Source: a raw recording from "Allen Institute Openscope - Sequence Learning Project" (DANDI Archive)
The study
Head-fixed mice on a running wheel passively watch three 2 s greyscale natural movie clips (A, B, C) while two-photon microscopy images four visual cortical areas at two depths each. The collection was made to ask whether cortical neurons come to predict a learned sequence, and whether this is common to several areas.

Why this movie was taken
It is one excerpt of many, not chosen for its content, from a training session with no earlier A-B-C training on record (repeats 461-471 of 500, 46 min in). Awake male mouse 703100, 135 days old, Cux2-CreERT2;Camk2a-tTA;Ai93(TITL-GCaMP6f); primary visual cortex (V1), 266 µm deep. GCaMP6f in upper-layer excitatory neurons brightens when a cell fires. Left: fluorescence. Right: same field as dF/F against each pixel's median in this clip, 0% (black) to +55% (white). Clips run back to back: A starts at -1.2 s, B at 0.8 s, C at 2.8 s, each again every 6 s. Mean running speed per 3 s is 16-27 cm/s, except 7 at 36-39 s. 161 frames over 59.58 s, about 0.37 s apart, each averaging 4 raw frames; 1.2 µm pixels. Motion-corrected by the authors, cropped, shrunk and smoothed; bleaching uncorrected. Flickering speckle is noise; steady brightness is lost on the right.

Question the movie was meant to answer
Which cells change in brightness, when, and is there any relation to the clips or to running?

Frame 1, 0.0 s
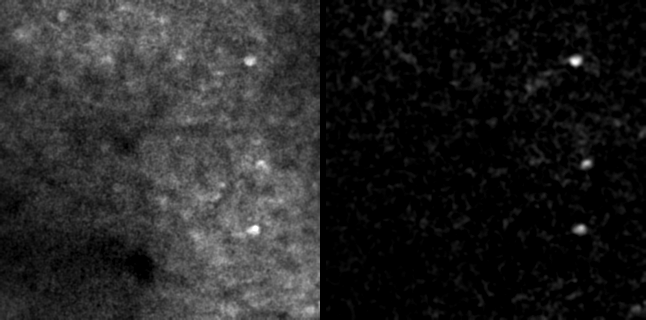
The tissue is layer 2/3 to upper layer 4 of mouse V1, where Cux2-lineage excitatory neurons receive visual drive from thalamus and layer 4, recurrent input from neighbours, and feedback from higher areas. When such a cell spikes, calcium enters through voltage-gated channels and GCaMP6f brightens within about a tenth of a second, then fades over several hundred milliseconds, so each 0.37 s frame blurs individual spikes into a burst-scale signal. Work in other mice shows that layer 2/3 firing is sparse and that running raises the gain of many V1 cells. Repeats of A, B and C every 6 s let us ask which cells lock to a particular clip moment, and whether running explains the rest.

The network is now sparsely active, 1.2 s into clip A in a running mouse. Three compact, soma-sized spots stand well above their own medians on one side of the field, the uppermost most strongly, so these neurons have probably just fired; most others are near baseline. Fainter diffuse signal beside the uppermost cell may be neuropil, meaning dendrites and axons. The dark patches in the fluorescence are probably vessels or their shadows, where silence cannot be read as inactivity. One frame cannot show whether the three cells follow clip A.

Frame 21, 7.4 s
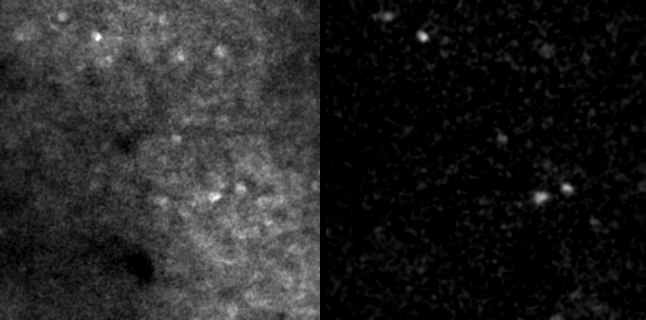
Activity passes between small, changing sets of neurons while the mouse keeps running, so locomotion alone cannot explain which cells fire when. The three cells bright at the start are back near baseline by about 1.5 s, as expected once calcium is cleared after a brief burst. One neuron just beside the lowest of them is active at 1.1 s, dips at 1.9 s and is brightest at 2.2-2.6 s, late in B; that rebound needs renewed spiking. Another, at the field edge, brightens from late B into C.

The first repeat gives a real candidate. Two neighbouring neurons right of centre light together 0.7 s into B at 1.5 s and 0.6 s into the next B at 7.4 s, and the right-hand one stays near baseline in between, so it may respond to a feature early in B. An upper-left neuron is also bright early in both Bs, but it starts late in A each time (0.7 and 6.7 s), so the switch to B cannot be its trigger. A neighbour of that cell, faint 1.2 s into A at first, is very bright at the same point in the next A. The original trio is not bright at 6.3 s, which weakens, without excluding, locking to A. Two repeats cannot separate visual tuning from chance.

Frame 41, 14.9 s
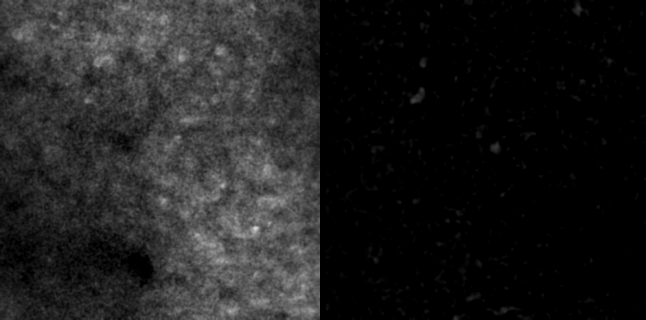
Small sets of cells keep taking turns, and three of them now repeat at similar points in B, so the clip is probably driving part of this activity. A central neuron active 1.0-1.1 s into the first two Bs fires more strongly 1.0 s into the third, at 13.8 s, then fades, as expected after a short burst. Its neighbour to the right brightens 0.6 s into B again at 13.4 s, for the third time. A lower neuron near the vessel-like dark area rises late in B at 8.2 and 14.2 s.

The companion of the early-B neuron argues against simple locking for every cell. It is bright during B at 7.4 s, dim at 8.6 s, strongly active in C and early A, and again late in A and through the next B, so it probably has broad drive or fires spontaneously. The upper neuron that joins late in B at 8.6 s has not yet repeated.

Diffuse signal rises by about 5% of resting fluorescence between 8.6 and 9.7 s, stays up through C, then falls 2% between 11.2 and 11.5 s, 0.7 s into A, as it did at the same point one cycle before. This fits shared input to neuropil that follows the clips. The field is nearly silent at 8.6-9.3 and 14.5-15.3 s, around B-to-C switches; running continues, so it does not explain these lulls.

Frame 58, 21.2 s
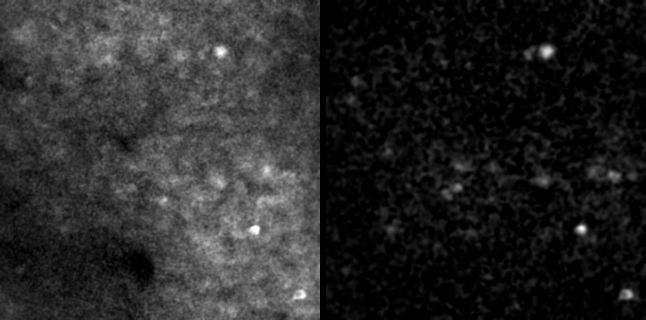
The population leaves its lull while one upper neuron fires in separated bouts. That cell is modestly bright in mid-C at 16.0 s, at baseline by 17.1 s, briefly active 1.1 s into A, and weak again at 18.2-18.6 s. From B onset at 19.0 s it stays very bright, near the top of the range from 19.4 to 20.5 s, and is still bright early in C. GCaMP6f decay from one burst cannot sustain this more than 2 s signal, so it probably kept spiking, and its activity across all three clips argues against strict tuning to one.

Elsewhere bursts are brief. A right-hand cluster neuron brightens by 16.8 s, peaks 0.3 s into A and is nearly baseline 0.8 s later. It also lit at the two previous C-to-A switches, so it may follow content near that boundary. Two other neurons bright at B onset were already firing at 18.6 s, late in A, and are decaying.

The neuron that peaked 1.0 s into the last B does not fire this time, so it is unreliable. Its right-hand neighbour does respond, 0.6 s into B at 19.4 s, for the fourth B in a row, which makes locking to early B likely for that cell. At 21.2 s two lower neurons are bright and diffuse signal is raised, so a lull around the B-to-C switch is not consistent.

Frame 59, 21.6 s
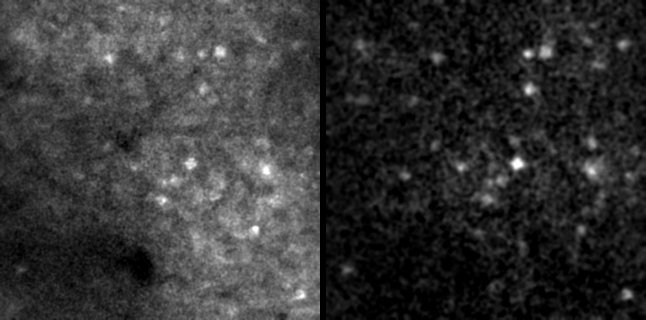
The network moves from firing in a few cells to near-synchronous recruitment of a scattered group, 0.8 s into clip C. In one 0.37 s step, roughly eighteen neurons rise above baseline. The strongest is a central cell, with others in the right-hand cluster and upper field, including the close neighbour of the persistently active upper neuron. That upper neuron dims slightly, as does the inner of the lower pair, as expected if their spiking has slowed; the outer of the pair barely changes.

So many cells rising together suggests shared input, perhaps a feature in C passing through their receptive fields, or a brief internal or arousal-linked fluctuation. Diffuse signal rises about 4% in the same step, the largest value so far, consistent with added neuropil activity. Diffuse signal also rose between about 0.1 and 0.9 s into each of the previous three Cs, and a smaller group of cells joined at 9.7 s, so part of this drive probably belongs to C. The number of cells recruited is far larger now, so something beyond the clip must set its size. Running speed, known only as 3 s averages, cannot explain a change this fast.

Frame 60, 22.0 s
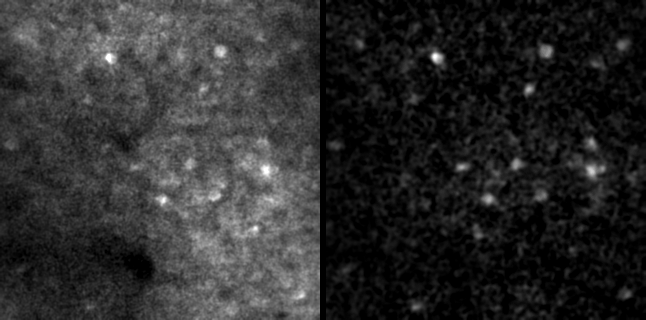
The shared recruitment breaks up within one frame, 1.2 s into C, as neurons that rose together follow separate courses. The close neighbour of the persistently active upper neuron drops to near baseline, while the central cell loses about half its signal. Falls this fast fit GCaMP6f decay after a brief burst; single spikes are mostly missed in population imaging of GCaMP6f mice (PMC8060029), so these flares probably each report several. The persistent upper neuron fades slowly and the brightest right-hand cluster cell hardly at all, so they probably keep spiking.

Other cells are still being recruited. An upper neuron on the opposite side of the field, modest at 21.6 s, is now the strongest responder, and a cell below and beside the central neuron rises modestly. Another lower central cell, recruited at 21.6 s, holds its signal. The diffuse signal falls by about 2%, as expected if shared drive was brief. Staggered peaks could reflect C's features crossing different receptive fields, or spread through local connections.

The persistent upper neuron was also bright at this point in C at 16.0 s, but its sustained firing since B makes that weak evidence for locking.

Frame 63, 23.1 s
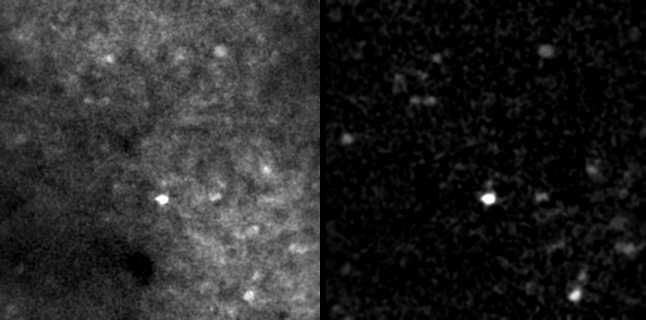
Activity narrows from a scattered group to a few strongly firing cells as C gives way to A at 22.8 s. The lower central neuron, modestly active at 22.0 s, surges by 22.7 s, late in C, and is still very bright 0.3 s into A, so it probably fired a high-frequency burst. Thin signal beside its soma at the peak may be calcium in proximal dendrites. Its upper neighbour flares only at 22.3 s, so even adjacent cells separate within one frame.

Two other neurons, one upper and one lower, also flare at 22.3 s and have lost most of their signal by 22.7 s, as expected after brief bursts. A different cell just below the latter lights up at 23.1 s, after A begins. The persistent upper neuron and the right-hand cluster wane, suggesting that their firing has slowed.

This handover could follow image content or ongoing network dynamics; the next C-to-A switch, at 28.8 s, will test whether the lower central neuron's burst repeats.

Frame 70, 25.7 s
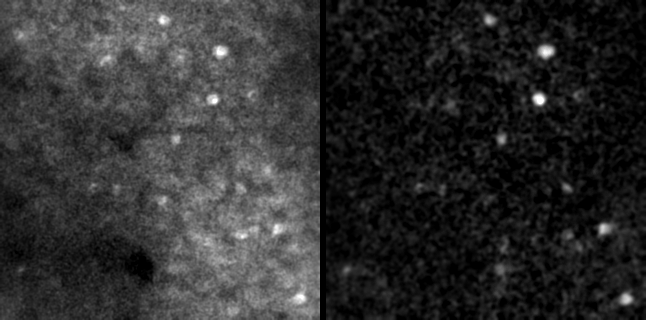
The network passes through a lull during A, then recruits a new scattered group early in B. The lower central neuron fades steadily from 23.1 s and is nearly at baseline by 24.6 s, which fits calcium clearance after its burst. One lower right-hand neuron fires against this trend, peaking 1.0 s into A and mostly fading by 24.6 s; it was also bright 1.2 s into A at 6.0 s. Diffuse signal drops about 4% between 23.1 and 23.5 s, 0.7 s into A. The same fall has followed every A onset so far, so it looks like shared input that follows the clips rather than a chance focus change.

After B begins at 24.8 s, the persistent upper neuron jumps from weak to very bright by 25.3 s, 0.5 s into B. It was also active in the previous B, but its firing in A and C still argues against strict tuning. The early-B neuron right of centre rises at 25.3 s, for the fifth B in a row, so its response is now the clearest clip-locked one. At 25.7 s a neuron below the persistent cell, weakly active at 24.6 s, flares, several others join and diffuse signal rises by about 3%. This staggered recruitment probably mixes B's image content with recurrent activity; the fairly constant 3 s running averages explain neither the lull nor the recovery.

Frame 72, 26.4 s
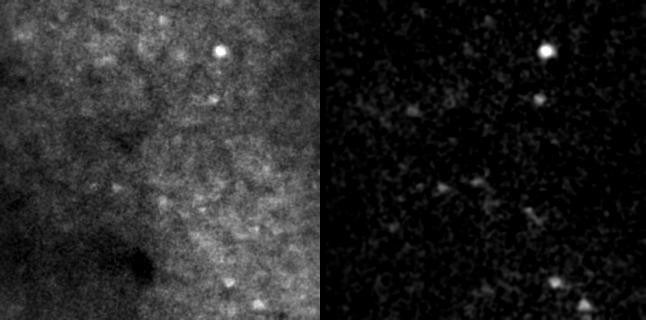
The network keeps exchanging active cells as B runs on, while one upper neuron stays strongly driven. That neuron, very bright since 25.3 s, dims at 25.7-26.1 s and recovers at 26.4 s, 1.6 s into B, almost to its starting level. With decay this fast in GCaMP6f, such a rebound needs renewed spiking. The neuron below it stays bright through 26.1 s and then loses about half its signal, suggesting that its firing slows.

Briefer responses surround these two. A close neighbour of the lower one appears only at 26.1 s, when a central neuron also flares, and the latter has mostly faded one frame later. The cells on the right and at the lower edge fall away from 25.7 s, while two different lower neurons are bright by 26.4 s. One of those two was also bright late in the first B, at 2.6 s, but not in every B since.

Diffuse signal, raised at 25.7 s, is falling by 26.4 s. Faint elongated signals at 26.4 s may be active dendrites, but they are near the noise. The staggered timing fits B's features reaching different receptive fields, or recurrent activity; 3 s running averages cannot explain it.

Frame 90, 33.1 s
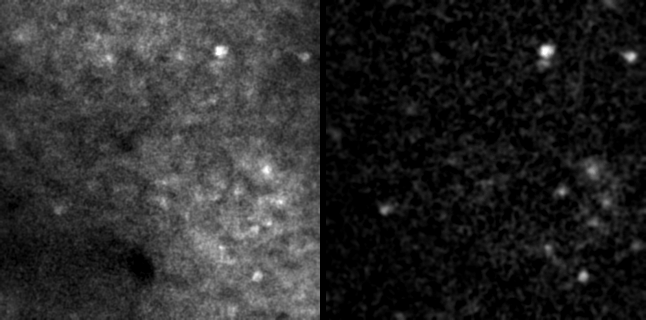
One upper neuron keeps firing while its neighbours take brief turns, so the network changes membership around a sustained cell. That neuron is bright through B, C, A, B and into C; it dips at 27.2 s, recovers at once, and then stays near the top of the range to 32.8 s, where finer changes cannot be read. Calcium decay cannot explain nearly 7 s of signal, so it probably keeps spiking with little regard for the clip.

The scattered recruitment seen 0.8 s into C at 21.6 s does not recur at 27.6 s. A weaker one comes later, at 28.3-29.0 s, as C ends. Two central neurons and a cell at the lower corner flare then, before A begins, and mostly fade by 29.8 s. One is the multi-clip neuron seen since 1.5 s; the other is the upper neighbour of the earlier lower central neuron, which stays quiet, so that cell's burst did not repeat. A small lower neuron does repeat here: it has brightened at the end of every C so far, between about 1.6 s into C and A onset, sometimes faintly.

Diffuse signal falls about 4% between 29.0 and 29.4 s, again 0.6 s into A. A lower right-hand neuron, already active in A at 29.8 s, is very bright by 30.5 s, before B, so B cannot have started it. By 33.1 s it has faded and the right-hand cluster re-engages with raised diffuse signal.

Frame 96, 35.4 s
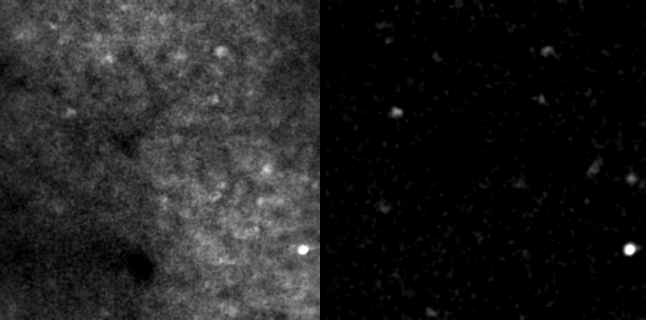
The network hands activity from the persistent upper neuron to cells firing at different times, then falls quiet early in A except for one strong burst. The persistent neuron dims from 33.1 s and is weak by 34.6 s, so its long run of spiking is ending.

At 33.9 s, 1.1 s into C, two upper neurons flare together and then fade over about a second, consistent with brief bursts and calcium clearance. The one on the far side is the neuron that peaked 1.2 s into C at 22.0 s. It is a candidate for C, but it stayed quiet at this point in the C between, so its response is unreliable at best. The other flared 0.9-1.3 s into B at 25.7-26.1 s, which argues against tuning to C alone.

The right-hand cluster stays active through mid-C, then wanes. A lower cell at the field edge starts firing by 35.0 s, 0.2 s into A, and is brighter at 35.4 s, implying continued spiking. Diffuse signal drops by more than 4% between these frames, 0.6 s into A, as in every cycle so far. A fall that keeps this timing during fast running is better explained by the clips than by slowing, which may be starting within the 36-39 s average.

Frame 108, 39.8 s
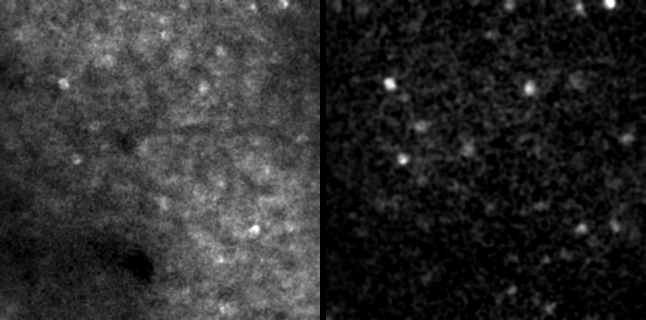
The network falls into a quiet stretch as the mouse slows, then recruits a scattered group 1.0 s into C. The lower edge cell loses most of its signal by 36.1 s, as its burst ends, while a few other neurons fire modestly late in A. From 36.9 to 37.6 s almost no cell is active, about as quiet as at 14.5-15.3 s during fast running. Lower gain at 7 cm/s is possible, but the same part of the cycle was nearly as sparse at 6-9 and 12-15 s, so slowing is not needed to explain it. The early-B neuron rises only faintly, about 9% against 21-31% in the six earlier Bs; reduced gain could contribute, though one repeat cannot show it.

Diffuse signal recovers between 37.2 and 38.0 s, rising about 5% in early to mid-B as in earlier cycles. Slow running therefore did not abolish the shared drive.

Several neurons brighten between 39.1 and 39.8 s, most strongly one at the upper edge that was already rising. One upper neuron also joined the recruitment 0.8 s into C at 21.6 s, but it fired at 36.1 s in A too, which argues against strict C tuning. Running is faster again in the 39-42 s average, so C's content and arousal cannot be fully separated.

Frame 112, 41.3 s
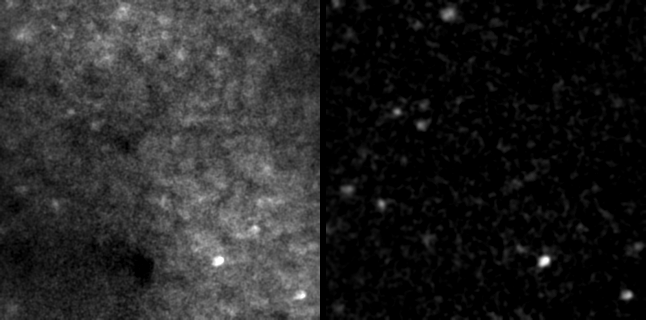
The scattered mid-C group dissolves into a different set of neurons, about as large, which fires across the C-to-A switch at 40.8 s. The two bright upper neurons lose most of their signal by 40.2 s, as expected after brief bursts. A neuron below them, weak at 39.8 s, surges at 40.2-40.6 s, with faint signal beside its soma that may be calcium in a proximal dendrite. Two close neighbours are bright just as it begins to wane, at 41.0 s, and all three are weak by 41.3 s.

One lower neuron, bright from 40.2 s through 41.3 s, probably keeps spiking across both clips. A lower-corner cell flares at 40.6 s, before A begins, so A's onset cannot have triggered it; it was also bright at the end of C at 28.7 s. The small late-C neuron in the lower field lights again at 40.6 s, as it has near the end of each C.

Diffuse signal drops by about 4% between 41.0 and 41.3 s, 0.5 s into A, the seventh such fall in seven cycles. It is larger where resting tissue is brighter, whereas light leaking from the display would add about equally everywhere, and the tissue pattern shows no matching focus change. A clip-linked fall in shared neuropil activity is therefore the best reading.

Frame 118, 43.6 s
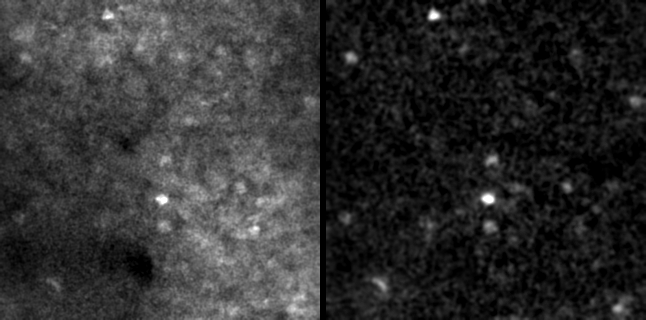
The network passes through a sparse phase in A, then recruits central neurons after B begins at 42.8 s. At 41.7 s, 0.9 s into A, an upper right-hand neuron flares and soon fades. It is the uppermost of the three cells bright 1.2 s into A at the start, but it was silent in the As between, so its link to A is weak. A lower right-hand neuron that lights up with it stays bright through 42.5 s, probably by continued spiking, then wanes as a close neighbour fires at B onset. It is the lower right-hand cell that became active 1.0 s into A at 29.8 s.

By 43.2 s two central neurons are active; one surges at 43.6 s, 0.8 s into B, as a third joins. The surging cell is the lower central neuron that burst late in C at 22.7 s, not the one that fired 1.0 s into B at 13.8 s, so it argues against tuning to a single clip. The early-B neuron right of centre does respond again, at 43.2-43.6 s. A curved process in the lower left, bright at 43.2-43.6 s, is probably an active dendrite.

Diffuse signal stays low through late A and climbs about 5% between 43.2 and 43.6 s, in line with the rise in earlier Bs and consistent with renewed neuropil input.

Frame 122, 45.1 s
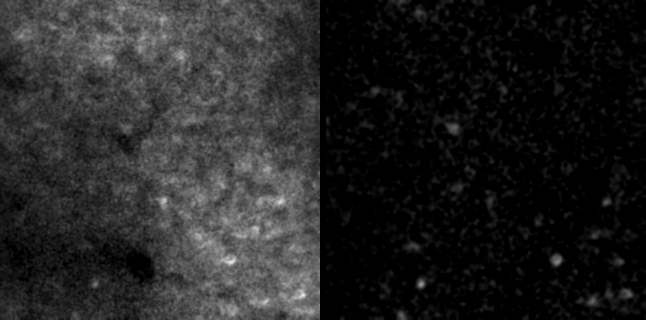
The network reaches a brief peak of scattered firing 1.1 s into B, then thins to a few cells as C begins at 44.8 s. Diffuse signal peaks with it at 43.9 s, so cells and neuropil probably share a drive that B has raised at about this point in nearly every cycle. The strong central neuron fades stepwise from 43.6 s to near baseline at 45.1 s, as expected from calcium clearance with little new spiking, and its two neighbours are already weak by 43.9 s. Meanwhile cells at both side edges brighten and a lower right-hand neuron flares, so recruitment is staggered.

A right-hand cluster neuron then fires hard at 44.3 s. Thin signal leading away from its soma is probably calcium in a proximal dendrite; it loses about a third of its signal in the next frame and most by 45.1 s. A lower neuron beside the vessel-like area starts by 44.7 s, before C, and stays active after the switch.

Diffuse signal falls from 44.3 s to about its resting level 0.3 s into C. This dip around the B-to-C switch is shallower than the early-A fall, so the two are separate phases of one clip-linked cycle rather than evidence against it.

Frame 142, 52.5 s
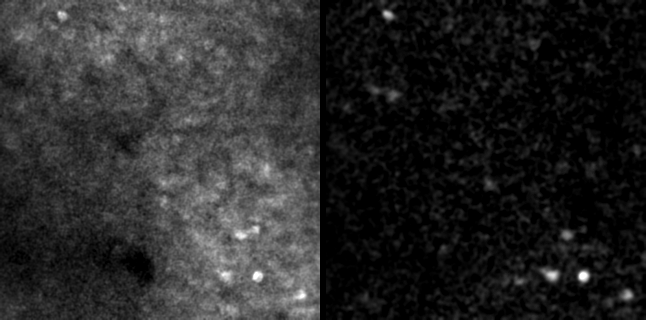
Two lower right-hand neurons fire at matching points in both successive C clips. The inner one brightens 1.3-1.5 s into C at 46.2 and 52.1-52.5 s, stays near baseline through A, B and early C, and also flared 1.5 s into C at 22.3 s. The corner cell becomes very bright 0.6 s into C both times, at 45.4 and 51.4 s, and fades slowly, still bright 0.9 s into A at 47.7 s. Such matched onsets fit separate features of C driving each cell, but both were silent or differently timed in other Cs, so the responses are unreliable. A neighbour of the inner cell lights 1.7 s into both Cs.

Steadier responses are smaller. The late-C lower neuron lights again at 46.5 and 52.5 s, as at the end of every C so far. The early-B neuron is weak at 49.5 s, while a cell above it responds 0.4 s into B at 49.2 s, as it has, sometimes faintly, in each B.

The central pair and lower-left cell active at 46.2 s are silent at 52.5 s. Three spots along a vessel edge brighten at 48.4-49.2 s, too early to be caused by B; the vessel outline also looks different, so tissue movement could contribute. An upper pair is active 0.7-1.1 s into B. Diffuse signal falls by about 3% by 47.7 s in A, keeping its usual timing. Running stays fast.

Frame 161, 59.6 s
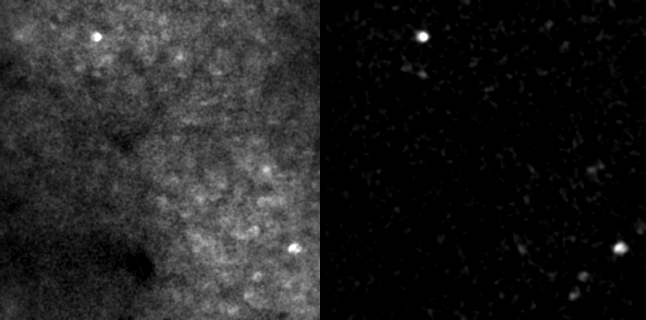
The network keeps exchanging active neurons through a full clip cycle, and its clip-locked part is uneven from cell to cell. The corner cell does not fire in this C. Of the two adjacent lower neurons lit at 52.5 s, the brighter stays near baseline through C and is weakly active only at 59.6 s, in A. Its neighbour fires strongly at 57.7 s, 0.9 s into C, and is fading at 58.5 s, so it joins a third C in a row but earlier in the clip. The small late-C neuron lights once more at 58.5 s, having done so near the end of all ten Cs. The early-B neuron, which responded clearly in most earlier Bs, is silent at 55.5 s, so even a well-timed response varies in gain.

An upper neuron bright just before B, at 54.7 s, fires again from A onset at 58.8 s, but was silent at the same point in the previous A. A side-edge cell fires at 54.7 s and, more weakly, late in C. Such variability suggests that internal state or recurrent input also shapes firing. In V1 recordings from other mice, responses to natural movies are likewise brief episodes with stable timing and variable gain (PMC8397750).

Diffuse signal is more dependable: it falls early in A at 53.2-53.6 and 59.2-59.6 s, completing ten falls in ten cycles, as expected for neuropil, which pools many processes.

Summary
In V1, upper-layer excitatory neurons combine visual, recurrent and feedback input. Spiking lets calcium in and brightens GCaMP6f, which fades within about a second once firing stops. Throughout this minute activity was sparse: most neurons stayed near baseline while small sets fired brief bursts and handed over to others. Beneath this turnover, diffuse signal followed the clips in every cycle. It fell 2-5% of resting fluorescence about half a second into all ten As, stayed low until B began, and usually rose in mid-B and again in C.

Broader scattered recruitment came mostly when diffuse signal was high: at 21.6 s (0.8 s into C, roughly eighteen cells), 25.7, 39.8-41.0 and 43.9 s. Each broke up within a few frames. One upper neuron differed, firing almost continuously at about 19.0-22.3 s and 25.3-33.9 s, across all three clips. Calcium decay cannot explain that, so it probably kept spiking.

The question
Which cells brighten and when is clear, and part of the activity is locked to the clips. A neuron right of centre rose 0.4-0.9 s into B in seven of the first eight Bs, then weakened. A cell above it rose 0.2-0.6 s into B, sometimes faintly, in all ten. A small lower neuron lit at the end of all ten Cs. With surrounding signal subtracted, about a third of 456 candidate spots (some overlapping) kept a consistent course over the 6 s cycle, against 2-4% at control periods of 5.2 and 6.7 s. Most large bursts were unreliable: cells bright in C at 46.2 and 52.5 s mostly failed in the next C.

Running showed no detectable relation. Over twenty 3 s averages its correlation was about 0.2 with both the number of active spots and the diffuse signal left after removing the clip cycle. The quiet stretch at 36.9-37.6 s fell in the one slow period, but 14.5-15.3 s was as quiet during fast running. With a single slow period this is a weak test. Nothing here tests learned prediction.

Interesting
1. The upper neuron's long bouts ignore clip boundaries. They could reflect slow changes in excitability, recurrent drive or internal state. I am fairly sure of the sustained activity, unsure of the cause. Test: extract its trace over all 500 repeats and compare it with pupil size and finely timed running.

2. Diffuse signal is a dependable clip-locked response, probably neuropil; neuropil is more reliable than nearby somata in V1 with gratings (PMC5519560). In another session of this mouse with clips in random order, signal rose early in A and later in B after several different predecessors, and was lowest on grey, so the pattern follows clip content more than the learned order. The fall in A is over twice as large in bright as in dim tissue and no matching focus change was found, so uniform display light cannot be its main cause; it could add to the B rise. Confidence is fairly high in the locking, moderate in its source. Test: measure light leak with the laser off and compare with clip luminance.

3. Adjacent neurons separate quickly: at 22.0 s the persistent cell's neighbour collapsed while it stayed bright. Neighbours may receive different inputs or differ in excitability. I am confident of the divergence, not the mechanism. Test: map their receptive fields and measure trial-to-trial correlations.

